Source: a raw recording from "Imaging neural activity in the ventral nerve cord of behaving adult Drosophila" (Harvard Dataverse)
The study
The authors open the dorsal thorax of adult flies for two-photon imaging of the nerve cord and neck connective while the legs move freely. Earlier work showed that artificially activating MDNs makes flies walk backwards; their native activity was unknown.

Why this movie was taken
It is one of many whole trials collected to assess MDN function. A tethered female expressing GCaMP6s and tdTomato in MDNs stands on an air-supported ball. Left: x-z cross-section of the neck connective; cyan is GCaMP6s (calcium), red is tdTomato (activity-independent), white is both. Spots are not individually identified and may include other axons; the fly's left and right are unrecorded. 0.145 µm/px horizontally; depth scale unknown. Each frame averages 2 scans, smoothed, with fixed contrast and no added motion correction, so shifts or changes shared by both colours suggest tissue motion. Right: infrared side view, one snapshot per frame; yellow tint marks pixels that moved during that frame, and black means no video (it covers 0.8-245.4 s). Steps and walking direction are not resolved. 300 frames, 0.821 s apart, 0-245.4 s. No air puff was detected; there is no control group.

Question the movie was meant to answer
Does the calcium signal in these axons change over the trial, and how, if at all, does it relate to the fly's movement?

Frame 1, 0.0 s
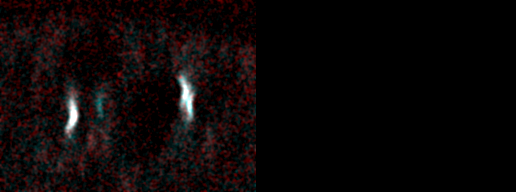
Moonwalker descending neurons (MDNs) carry commands from the fly's brain to its leg-control circuits. Other work describes four of them, two on each side of the midline (PMC13001486), with cell bodies in the brain and axons that run through the neck connective into the nerve cord, where they reach the leg neuropils. Forcing them to fire makes flies walk backward (PMC7710706), but that does not show when they fire on their own. Here the axons are cut in cross-section as the tethered fly moves its legs on a ball. When spikes arrive, voltage-gated channels should admit calcium, which brightens GCaMP6s. Its slow decay blurs individual spikes into an envelope of activity. tdTomato does not respond to calcium, so it helps separate activity from tissue movement.

At the start, two strongly labelled profiles lie about 16.5 µm apart, probably MDN axons on opposite sides of the connective, and both reporters are bright in each. Their stretch in depth probably owes much to optical blur. A fainter profile beside one of them shows mainly GCaMP6s and could be a weakly labelled MDN or another axon. Bright GCaMP6s alone does not mean firing, since expression level also sets it, so this frame is only a reference. Behaviour video has not begun, so the fly's movement is unknown.

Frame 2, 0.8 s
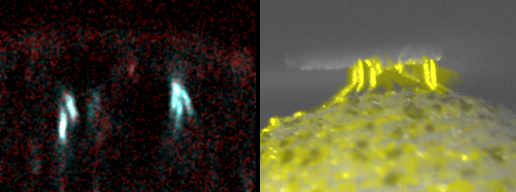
The fly is already moving: several legs change position within this frame, and the ball's surface shifts beneath them. The fly is therefore probably driving the ball, although it could be walking forward, walking backward or struggling.

Leg and body effort probably also tugs on the neck connective. Both main axon profiles and the faint one beside them shift the same way, by up to about 1.5 µm, in both reporters. The main profiles now look split, most likely because the tissue moved between or during the two averaged scans, so this is not good evidence for separate axons of the two MDN pairs.

Both main profiles look richer in GCaMP6s relative to tdTomato than at the start, which would fit calcium entering MDNs on both sides as the fly moves. That reading is tentative, since bright pixels may be saturated, the motion smears them, and there is no earlier behaviour video to show whether the movement had just begun.

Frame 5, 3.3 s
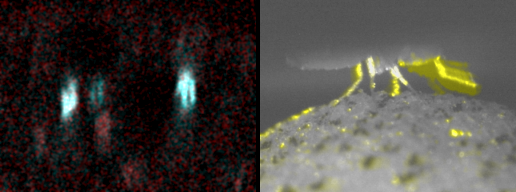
Calcium in both presumed MDN axons probably climbs as the fly moves in bouts. The ball's motion eases at 1.6 s, surges at 2.5 s and has nearly stopped by 3.3 s. GCaMP6s relative to tdTomato rises during the surge to roughly one and a half times its starting balance on both sides, and stays high once the ball stops. Spikes shared by both sides are the likely cause, with slow indicator decay or continued firing holding the signal up. Saturation of the brightest pixels makes the size of the rise uncertain.

At 3.3 s the main mover is one leg at the end of the body, swept clear of the ball. That could be reaching, searching or part of grooming, so driving the ball and moving a limb in the air are separate behaviours here.

The connective is displaced with these bouts. Both main axon profiles are compact at 1.6 s, become doublets about 3-4 µm apart on both sides at 2.5 s, and close up again at 3.3 s. This matched doubling supports one profile per side caught at two positions, probably as effort in the legs or body tugs the neck.

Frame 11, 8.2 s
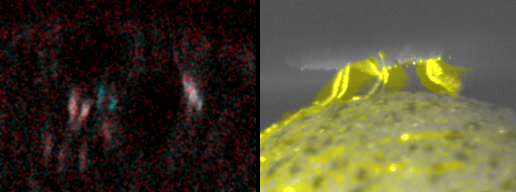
Calcium in both presumed MDN axons has probably fallen while the fly stands almost still. From 4.1 to 7.4 s the ball barely moves and only the limb at the end of the body keeps sweeping through the air. Over the same period, GCaMP6s drops to about half relative to tdTomato on both sides, clearest between the compact profiles at 4.1, 6.6 and 7.4 s. The faint neighbour stays rich in GCaMP6s, which argues against general loss of the calcium signal. A likely cause is that MDN firing slowed, letting pumps clear calcium as the indicator decayed.

At 5.7 s the profiles are distorted while the ball is still, so limb or body effort alone can probably displace the connective.

By 8.2 s several legs and the ball move vigorously, yet GCaMP6s has not visibly recovered. Ball movement therefore need not bring an immediate MDN response, although a lagging rise remains possible.

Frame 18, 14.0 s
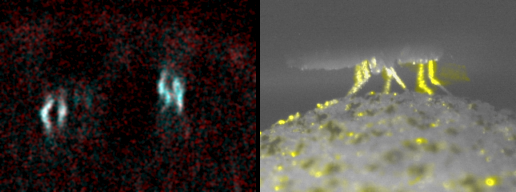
Calcium rises abruptly in both presumed MDN axons near the end of this interval, the clearest activity-like event so far. From 8.2 to 12.3 s the fly moves its legs and repeatedly drives the ball, yet both axons stay poor in GCaMP6s relative to tdTomato. Then, during a new surge of ball motion at 13.1 s, GCaMP6s jumps on both sides within one frame. The faint neighbour does not brighten with them, and distortion of the profiles in the preceding frames brought no such shift in ratio, so tissue movement alone is a poor explanation. Probably a burst of spikes shared by both sides admitted calcium.

Several seconds of movement without a response make the lagging rise I left open at 8.2 s unlikely. MDNs are probably recruited in particular bouts, perhaps backward stepping or a change of movement, but direction is unresolved. GCaMP6s remains high at 14.0 s as the ball nearly stops, which could reflect slow decay or continued firing.

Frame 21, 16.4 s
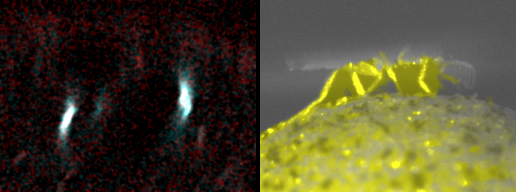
Calcium in the presumed MDN axons dips modestly as the fly pauses, then partly recovers in a much stronger bout of leg movement. At 14.8 s the ball is almost still, and both axons have lost roughly a fifth to a quarter of their GCaMP6s relative to tdTomato. The opposite axon still looks richer in it only because it started richer; the two sides decline together. Both remain well above their level at 12.3 s, so slowed firing with calcium clearance would explain a dip within one sustained episode better than an end to it.

Leg movement and ball motion resume at 15.6 s without a clear rise, although smear makes the ratio hard to judge. By 16.4 s several legs sweep widely and the ball moves vigorously. Both axons are compact and bright again, while the faint neighbour barely changes. Some renewed firing is likely, but these bright profiles are partly saturated and refocused, so the size of the recovery is uncertain.

Here calcium stays raised both through a brief pause and into vigorous movement. It cannot show whether MDNs drive the movement or accompany it, or whether the fly is backing up.

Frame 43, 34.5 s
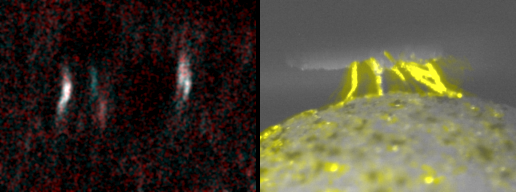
Calcium in the two presumed MDN axons falls, then rises again as the fly briefly stops and restarts. Both axons remain rich in GCaMP6s at 19.7 s, lose some by 22.2 s, and are dominated by tdTomato from 25.4 to 28.7 s. Slower firing would let pumps clear calcium over such seconds. At 29.6 s the ball comes almost to rest for about one frame, and GCaMP6s already begins to recover on both sides; it is higher still at 30.4 and 31.2 s as strong ball motion resumes. A shared burst beginning around the halt is likely. By 34.5 s the signal has slipped only a little as the ball slows. The faint neighbour stays rich in GCaMP6s.

The connective is often displaced, but smear alone is a poor explanation: doubled profiles are GCaMP6s-rich at 19.7 and 31.2 s, while distorted ones at 25.4 and 28.7 s are not.

The ball moves vigorously at 25.4 s while calcium is low, so movement vigour alone does not set MDN activity. MDNs may be recruited when the fly changes what its legs are doing, for example at a halt or reversal, but direction is not resolved.

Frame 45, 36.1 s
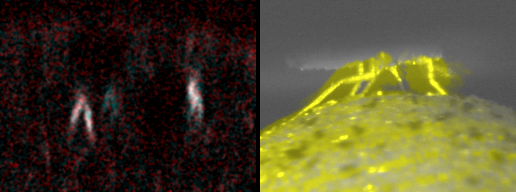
The fly drives the ball harder, but the presumed MDN axons show no clear new calcium burst. At 35.3 s, as the legs take up new postures, the axon opposite the faint neighbour looks slightly richer in GCaMP6s, with only part of its partner following. By 36.1 s most of the ball's surface is moving, yet tdTomato is again prominent in both axons. So small and short a change could be flicker or smear, and the strong ball motion adds another case where vigour alone does not predict MDN activity. A lagging response cannot yet be excluded.

The neck connective swings sideways by about 2-2.5 µm, probably tugged by leg and body effort. The axon beside the faint neighbour becomes a fork, and both the neighbour and the opposite axon show weaker versions, which favours displacement between the averaged scans over a real branch or a second MDN. A tdTomato-rich profile near the neighbour at 34.5 s is gone by 35.3 s, probably another structure carried through the imaging plane.

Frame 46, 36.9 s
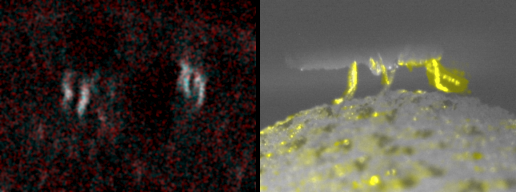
The fly eases off after its hard push on the ball. One leg that had been stretched far out along the ball now stands more upright, another leg and the limb at the end of the body are still moving, and only scattered patches of the ball's surface register motion.

The two presumed MDN axons may be regaining calcium as this happens: tdTomato is less prominent in both, leaving them balanced or slightly rich in GCaMP6s. That would fit a weak, delayed response to the bout, or firing linked to the change from driving the ball to repositioning the legs. One frame cannot separate these from flicker, and both axons are dimmed by smear.

The connective is still being displaced, since both axons appear as doublets about 2 µm apart. This matched doubling strengthens the case against a real branch at 36.1 s. The faint neighbour is nearly lost, probably through smear or movement out of the imaging plane, so it cannot serve as a comparison here.

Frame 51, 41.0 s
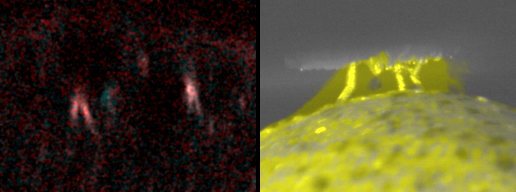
Calcium in both presumed MDN axons holds for one more moment as the fly eases off, then falls through a halt and into a new, stronger bout. At 37.8 s both axons are compact with GCaMP6s still up, at much the same balance as at 36.9 s and at 31-33 s, so this is the end of a moderately raised stretch rather than a new peak. The ball then stops at 38.6 s, with only the limb at the end of the body sweeping. GCaMP6s begins to fall relative to tdTomato in both axons there, and by 40.2 s it is little more than half its 37.8 s balance. tdTomato dominates both at 40.2 and 41.0 s, when several legs sweep widely and most of the ball is moving.

Slower firing with calcium clearance would explain a decline over these seconds. The faint neighbour stays rich in GCaMP6s, and the doubled profiles at 36.9 s were not tdTomato-dominated, so the forked shapes cannot easily explain the change.

MDN activity therefore does not track movement vigour here. It also falls through this halt, unlike the rise around the halt at 29.6 s, so stopping alone is not enough to recruit it; walking direction remains unresolved.

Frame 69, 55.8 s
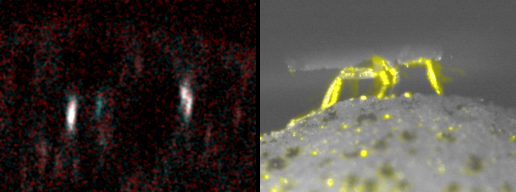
Calcium in both presumed MDN axons stays low through a long stretch of leg movement, then rises as the fly slows to a brief halt. From 41.0 to 53.3 s the legs sweep widely and keep moving the ball, yet tdTomato dominates both axons. GCaMP6s begins to recover at 54.2 s, while most of the ball is still moving, and keeps climbing as the ball slows at 55.0 s and is nearly still at 55.8 s with several legs changing posture. Shared spiking that starts about 1.6 s before the halt is the likely cause. Less smear sharpens all the profiles at 55.8 s, including the faint neighbour, but compact axons at 6.6 and 7.4 s were poorer in GCaMP6s, so refocusing alone is a poor explanation for the shifted balance.

The connective is pulled hard during the drive: at 46.0 s each axon appears at two positions about 5-7 µm apart, probably through leg and body effort.

Over 12 s of driving without a rise makes a simple delayed response to pushing less likely. MDNs may help to bring about a halt or a change of leg action, since the rise leads the stop here, but the falls through the halts at 4.1-7.4 and 38.6 s show that stillness alone does not recruit them.

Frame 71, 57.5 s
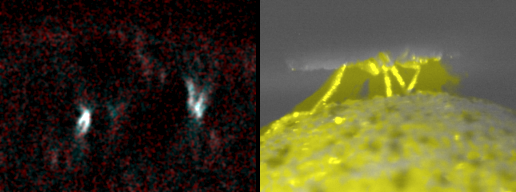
Calcium probably climbs further in both presumed MDN axons as the fly launches a vigorous new bout, with most of the ball moving and several legs sweeping to new postures. At 56.6 s the connective is yanked about 5-6 µm, so each axon appears twice. On both sides, the copy near the resting position is richer in tdTomato and the displaced copy is richer in GCaMP6s. If the resting copy was scanned first, spikes admitted calcium within a fraction of a second as the tug began, although imaging a different stretch of axon could also alter the ratio. By 57.5 s the copies have nearly merged and both axons are GCaMP6s-rich, while the faint neighbour stays dim, which favours a shared MDN burst over displacement alone.

The rise therefore runs from the slowing at 54.2 s, across the halt, into this bout, so MDN recruitment spans the transition rather than belonging to the stop or the start alone. Since earlier drives lacked such calcium, MDNs probably join only certain leg actions, perhaps a switch to backward stepping, but direction is unresolved.

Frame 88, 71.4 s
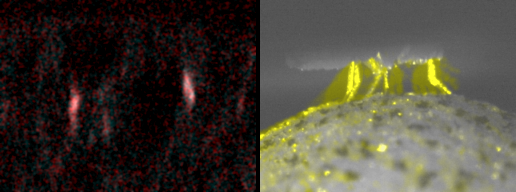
Calcium in both presumed MDN axons falls back within about 5 s and stays low, although the fly keeps driving the ball. Both axons are losing GCaMP6s relative to tdTomato by 59.9 s, and tdTomato dominates from 62.4 s onward. Firing probably stopped or slowed soon after 57.5 s, letting pumps clear calcium while GCaMP6s decayed. MDNs therefore seem to join only the start of this bout, or a particular leg action within it, rather than sustain the drive.

At 68.9 s the connective is tugged so that each axon appears twice, about 3 µm apart, but both copies are tdTomato-rich. Displacement alone need not raise the ratio, which supports real calcium entry at 56.6 s.

By 71.4 s the fly has repositioned its legs, the ball has largely slowed and both axons are compact, yet calcium remains low. This easing thus lacks the rises seen around the halts at 29.6 and 55.8 s, weakening the link to stopping. The neighbour is now too faint and mixed to be a good control.

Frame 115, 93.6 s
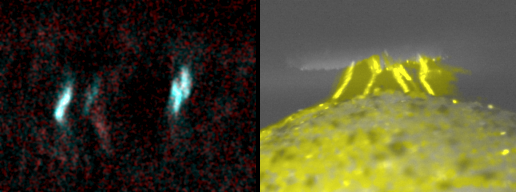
Calcium in both presumed MDN axons rises sharply twice. At 75.5 s most of the ball is moving and both axons are still dominated by tdTomato, but over the next two frames GCaMP6s recovers steeply on both sides, to roughly three times its earlier balance by 77.2 s, with no halt of the ball. It then stays high and uneven for about 8 s, regaining its height at 82.9-84.6 s as the ball eases briefly, so firing probably continued or recurred. It ebbs from 85.4 s, with the reporters nearly balanced at 86.2 s and tdTomato prominent again by 90.3 s as pumps clear calcium.

The second surge jumps within one frame at 92.0 s, while most of the ball still moves. At 92.8 s the ball is almost at rest and only the limb at the end of the body sweeps; by 93.6 s the legs drive it again and both axons are strongly GCaMP6s-rich, the faint neighbour far less. A shared burst of spikes thus leads this abrupt halt and outlasts it.

Doubled profiles are GCaMP6s-rich at 78.8 s but not at 90.3 s, so tissue displacement alone does not explain these shifts.

The surge at 92.0 s resembles those at 13.1 and 54.2 s, each just before a halt, whereas the one at 77.2 s does not. MDNs may contribute to some halts or reversals, but direction is unresolved.

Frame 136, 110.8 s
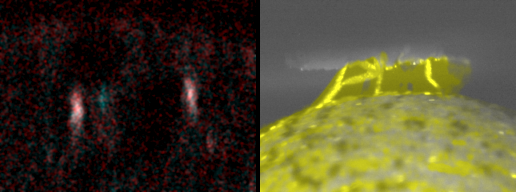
Calcium in both presumed MDN axons falls from its 93.6 s surge, although the fly keeps moving its legs and the ball throughout. GCaMP6s stays high until about 95-96 s, then no longer dominates either axon by 96.8-97.7 s. The reporters drift toward tdTomato by 103.4 s, rebound modestly on both sides to near balance at 105-106 s, and tdTomato clearly prevails at 108.3 and 110.8 s. Firing probably slowed sharply after the burst, with pumps clearing calcium, and a brief, weaker burst near 105 s probably held off the final decline. The faint neighbour stays rich in GCaMP6s, and the shift persists in the compact axons at 110.8 s, so smear alone is a poor explanation.

Leg and body effort probably still tugs on the connective, doubling both axons by about 3-4 µm at 96.8 and 105.1 s. At 96.8 s the paired copies differ somewhat in reporter balance even as calcium falls, which weakens my 56.6 s inference of calcium entry within a fraction of a second.

Sustained driving again lacks sustained MDN activity; walking direction remains unresolved.

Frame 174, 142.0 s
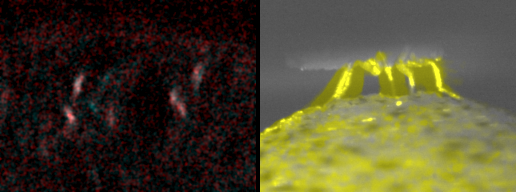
Calcium in both presumed MDN axons stays low up to 126.4 s, then rises in two steps as the fly keeps stepping or shifting its legs. GCaMP6s gains on both sides at 127.3 s and climbs steeply between 129.7 and 131.3 s. It stays high to about 133.8 s and has largely subsided by 135.5 s. Shared bursts of spikes are the likely cause, with firing then slowing so that pumps clear calcium. A smaller recovery on both sides peaks near 139.5 s, after the ball briefly eases at 137.9 s, before tdTomato clearly dominates again at 142.0 s.

Tissue displacement is a poor explanation. The connective is tugged by about 3-3.5 µm at both 115.7 and 131.3 s, doubling each axon, yet all the copies are tdTomato-rich at the first and GCaMP6s-rich at the second. The faint neighbour brightens much less than the main axons.

The ball moves broadly before, during and after the main surge, with no halt near it. MDNs therefore again appear to fire in brief episodes within ongoing movement, tied neither to vigour nor consistently to stopping. Backward stepping could be the missing link, but direction remains unresolved.

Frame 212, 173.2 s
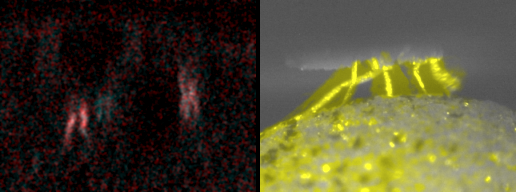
Calcium in both presumed MDN axons rises modestly, sinks to very low levels, and then shows only short, small recoveries during leg and ball movement. GCaMP6s recovers on both sides from 142.9 s, more weakly than in the 131.3 s surge, and is already slipping by 146.9 s. It keeps falling as the ball eases at 149.4 s, and from about 152 to 154 s tdTomato dominates more completely than at any earlier time. Near-silent MDNs with calcium clearance would fit. The balance lifts briefly on both sides near 161.7 s and again at 170.8 s, then tdTomato prevails at 173.2 s. Brief, sparse spiking could cause these, though they are small enough that smear or flicker could contribute. The neighbour keeps its GCaMP6s bias throughout.

The ball moves broadly at both 161.7 and 168.3 s despite the different reporter balance, so movement vigour still does not predict MDN activity. The easing at 149.4 s comes with falling calcium, another case where slowing does not recruit these neurons.

The axon beside the neighbour looks forked at 157.6 s, by about 1.5 µm, and again at 162.5 and 173.2 s, but it is single in most of the frames between. That reversibility favours displacement over two adjacent MDN axons, although two could run unresolved within one profile.

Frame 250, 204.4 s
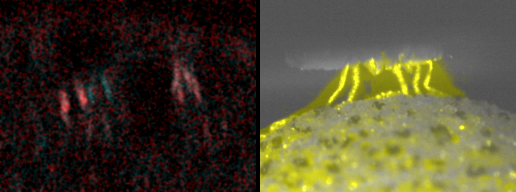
Calcium in both presumed MDN axons stays mostly low for these 31 s, with one modest shared rise, while the fly keeps moving its legs and the ball. The reporters move a little toward balance near 174.8 s, but tdTomato dominates both axons at 178.1 s. GCaMP6s then recovers on both sides at 180.6-182.2 s, to nearly twice its earlier balance and more strongly in the axon opposite the neighbour, and has faded again by 183.8 s. A weak, brief burst of spikes is the likely cause. tdTomato prevails again at 193.7 and 204.4 s; the balance at 199.4 s is mixed mainly in the opposite axon, so it is not a convincing shared burst. The neighbour's persistent GCaMP6s bias argues against failing indicator detection.

The ball turns fast enough to streak at 183.8 s as calcium is already falling, without a surge like that at 131.3 s, so rapid driving does not require strong MDN activity; direction remains unresolved.

The connective still moves with the fly. Both axons are single at 178.1 s, but at 204.4 s they and the neighbour are doubled by roughly 2.5-3 µm. This shared, reversible splitting again favours displacement over two adjacent MDN axons.

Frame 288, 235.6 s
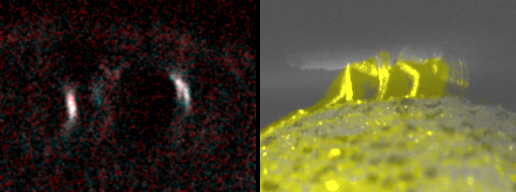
Calcium in both presumed MDN axons rises in three small to moderate steps after a low stretch. tdTomato prevails while the fly drives the ball from 205 to 212 s. At 213.4 s, just after the ball eases, GCaMP6s gains on both sides and holds until about 217.6 s. It gains again from 220.0 s, when the ball is nearly still and mainly one limb at the end of the body moves, and remains up at 220.8-222.5 s as driving resumes. A second halt at 223.3-224.1 s brings the opposite: calcium falls, and it is lowest at 225.8-226.6 s, after the ball turns fast enough to streak. The reporters come closer to balance by 230.6 s, and GCaMP6s is strong on both sides at 234.8-235.6 s. Shared increases in spiking probably admitted calcium each time.

Compact axons were tdTomato-rich at 220.0 s and the neighbour barely changes, so refocusing alone is a poor explanation for the late rise.

One halt coincides with a rise and the next with a fall, so stopping is neither necessary nor sufficient, and fast driving again comes with low calcium. The largest rise comes during broad ball motion, which would fit a particular leg action or backward stepping, but direction is unresolved.

The connective is still tugged, doubling the axons by up to about 4 µm at 209.3 and 224.9 s.

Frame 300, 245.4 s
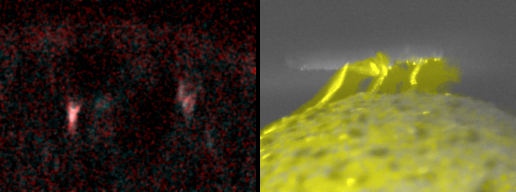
Calcium in both presumed MDN axons falls again within about 3 s of the 235.6 s rise, while the fly keeps shifting its legs and driving the ball. GCaMP6s weakens relative to tdTomato by similar proportions on the two sides from 236.4 s, and tdTomato prevails in both by 238.8 s. Spiking probably slowed, letting pumps clear calcium. The opposite axon looks more balanced at 243.8 s, but its partner does not follow and the shift does not last, so a shared burst is unlikely.

The connective is still tugged, with doublets about 1.5-2 µm apart at 240.5 and 242.1 s. The fall outlasts this doubling in the axon beside the neighbour, compact but tdTomato-rich at 245.4 s. The opposite axon is dim in both reporters there, probably displaced or smeared.

Over the trial, calcium rises in mostly shared episodes lasting seconds, usually during movement, and some begin just before or at a halt of the ball, but neither movement nor halting alone predicts them. Backward stepping remains a plausible but untested link, and cause cannot be inferred.

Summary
Moonwalker descending neurons (MDNs) carry commands from the brain through the neck to leg circuits. Spikes should admit calcium and brighten GCaMP6s; pumps then clear it, while tdTomato stays insensitive. In this trial, two presumed MDN axons, one profile per side about 16.5 µm apart, showed shared calcium rises lasting seconds. Strong ones came at about 0.8-4, 13-20, 54-58, 77-86, 92-96 and 130-134 s, with moderate or small ones at about 30-38, 106, 139, 144, 181, 213-222 and 229-236 s. Most subsided within a few seconds, probably as firing slowed. Between rises tdTomato dominated, notably at 41-53, 63-75, 112-126 and 151-160 s. The floor of the GCaMP6s signal and the height of later rises were also lower than at the start, through less activity, bleaching of the indicator or both. The fly moved its legs and the ball through most of the trial, with short halts, and its effort probably tugged the connective, repeatedly doubling the axon profiles.

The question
Calcium does appear to change: the reporter balance doubles or triples within one to three frames at 13.1, 77.2 and 92.0 s and rises on both sides together. Repeated recoveries rule out irreversible bleaching as the sole cause, and copies of displaced axons are all tdTomato-rich at 115.7 s but all GCaMP6s-rich at 131.3 s, which argues against displacement. The same balance rose after at least three of five air puffs in another fly, so it can report responses. The link to movement is loose. How much of the ball moved bore almost no overall relation to calcium, and vigorous driving often came with low calcium (25.4, 41.0, 224.9 s). Around abrupt slowings calcium averaged about a fifth higher than in the preceding seconds: it rose just before or at the halts at 14.0, 29.6, 55.8, 92.8 and 220.0 s. But it fell through those at 4.1-7.4, 38.6 and 223.3 s, other rises had no halt, and another trial of the same fly did not clearly show the association. A role in halting or reversing is therefore only a lead. Backward walking was not resolved, so it remains untested, as does cause. Saturation, smear and one fly limit confidence.

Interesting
1. The two axons rise and fall together closely throughout, and no consistent leader appears at this time resolution. Electrical coupling could contribute: gap junctions between MDNs support synchronous firing in other work (PMC13001486), though shared input would look the same. Small differences remain, as at 181-183, 199.4 and 243.8 s, when the axon opposite the neighbour is relatively richer in GCaMP6s. Confidence is high for shared change, low that the differences reflect unequal firing, perhaps during turning; faster ratio traces aligned to ball rotation, with and without coupling, would test both.

2. The faint neighbour stays GCaMP6s-rich and follows the main axons only weakly. It may be another descending or ascending neuron, or an MDN with little tdTomato; spill of light from the bright axon could explain the weak following. Confidence is moderate that its activity differs, low on identity; tracing it to its cell body or sparse labelling would help.

3. The connective is displaced by several micrometres, up to about 7, often during leg movement. Body effort may strain neck axons, and perhaps excite stretch-sensitive cells. Confidence is high for displacement and low for any sensory effect; moving the head or legs passively while imaging activity-independent and calcium reporters would separate these.

